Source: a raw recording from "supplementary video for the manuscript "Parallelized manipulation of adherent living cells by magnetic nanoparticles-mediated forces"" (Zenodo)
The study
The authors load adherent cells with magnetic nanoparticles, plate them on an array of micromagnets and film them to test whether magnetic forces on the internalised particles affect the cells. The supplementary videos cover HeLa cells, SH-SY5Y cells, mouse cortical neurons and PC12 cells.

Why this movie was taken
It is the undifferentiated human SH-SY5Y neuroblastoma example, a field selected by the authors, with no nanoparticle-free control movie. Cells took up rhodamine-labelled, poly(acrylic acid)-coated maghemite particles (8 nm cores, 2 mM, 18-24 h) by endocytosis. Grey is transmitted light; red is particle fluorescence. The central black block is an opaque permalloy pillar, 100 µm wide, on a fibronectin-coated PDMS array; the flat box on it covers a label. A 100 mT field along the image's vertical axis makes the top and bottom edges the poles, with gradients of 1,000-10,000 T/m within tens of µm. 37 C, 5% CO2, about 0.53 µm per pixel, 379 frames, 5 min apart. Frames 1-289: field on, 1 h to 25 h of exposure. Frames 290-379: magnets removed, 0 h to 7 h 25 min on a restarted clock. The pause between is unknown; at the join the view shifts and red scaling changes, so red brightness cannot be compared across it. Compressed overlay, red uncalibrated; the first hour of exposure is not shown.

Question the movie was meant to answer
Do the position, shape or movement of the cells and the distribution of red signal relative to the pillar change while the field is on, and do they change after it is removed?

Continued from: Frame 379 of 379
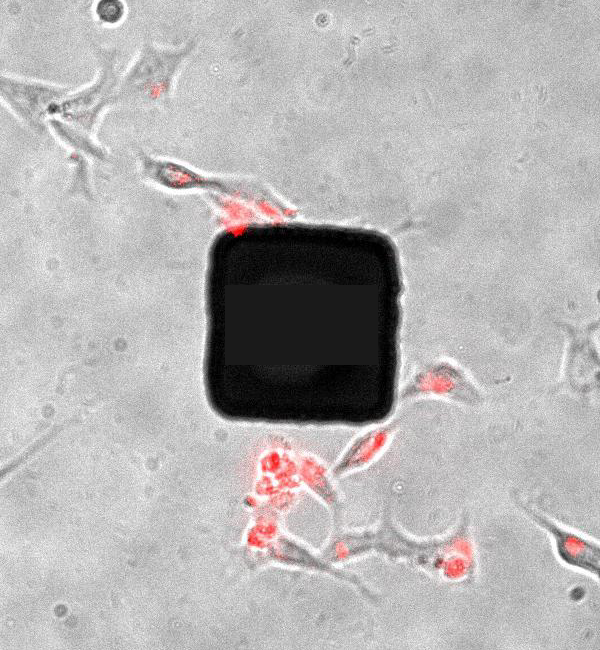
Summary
SH-SY5Y cells crawl on fibronectin using actin protrusion, adhesion and actomyosin contraction. Their rhodamine-labelled particles, presumably in endosomes, are normally carried by microtubule motors; near a magnetised pole, magnetic pull probably competes with those motors. At 1 h, labelled cells already touched both poles. By about 2 h 45 min, label at the lower pole was packing against the edge, and by 6 h 45 min to 9 h 20 min cells there sent out nearly label-free processes while bands of label persisted at the poles. Cells kept spreading, retracting and crawling. Rounded or loose labelled bodies moved about 25-60 µm onto a pole within single 5 min steps, at about 2 h 30 min, 12 h 15 min, 13 h 55 min and 16 h 15 min, and probably once more at 21 h. In attached cells cargo came in more slowly, around 19 h and 24 h, after the cell had crawled to the upper pole with label mid-body. After magnet removal, label beside both edges fell to a small fraction within about 40-70 min. A loaded cell carried its label around the upper corner within 55 min, and by 7 h 25 min the lower edge was clear. A new upper patch, however, formed without the external magnets.

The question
This movie answers it partly. With the field on, label redistributes toward both pole edges. The strongest evidence is the abrupt poleward steps of rounded or loose loaded bodies (frames 18-19, 135-136, 155-156, 183-184 and 240-241) and the slower gathering in attached cells (frames 213-219 and 274-284), while label far from the pillar mostly stays within cell bodies. Attached cells change shape and position throughout, but their paths show no consistent attraction, and many contact or leave the pillar by their own motility. After removal, label leaves both edges and travels with cells (frames 290-304 and 322), fitting release. The evidence is weakened by the upper patch in frame 379, dense label against the non-pole flank in frame 322, the unrecorded pause, the changed fluorescence scaling and the missing unloaded control. A magnetic effect on cargo and on weakly attached loaded bodies is likely; one on the behaviour of attached cells is unproven.

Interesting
First, cells part from their cargo. A rounded cell lost most of its label to the pole in one step (frames 135-136), a dividing cell probably gave up one loaded half (183-184), and nearly label-free cells emerge from heavily labelled pole groups (149-186 and 236-284). Loss from rounded cells is fairly convincing; shedding by spread cells is not, since they may have carried little from the start. Membrane and lysosome markers, with single-cell tracking and mixed loaded and unloaded cells, would distinguish these.

Second, a tethered cell travels about 70 µm in 15 min along its own tail (frames 286-289), another nearly label-free cell is pulled to a flank (182-187), and other cells recoil after the field ends. Stored tension released by adhesion failure is moderately likely. Laser-cutting tails, with and without myosin inhibition and in unloaded cells, would test it.

Third, label still collects against pillar walls without the external magnets (frames 322, 353 and 379), although some is later unpacked. Wall adhesion, crowding and contraction could hold cargo there, with residual magnetisation possible at the poles. I am confident it happens but not why. Non-magnetic pillars of identical shape and coating, plus remanence measurements, would separate these.

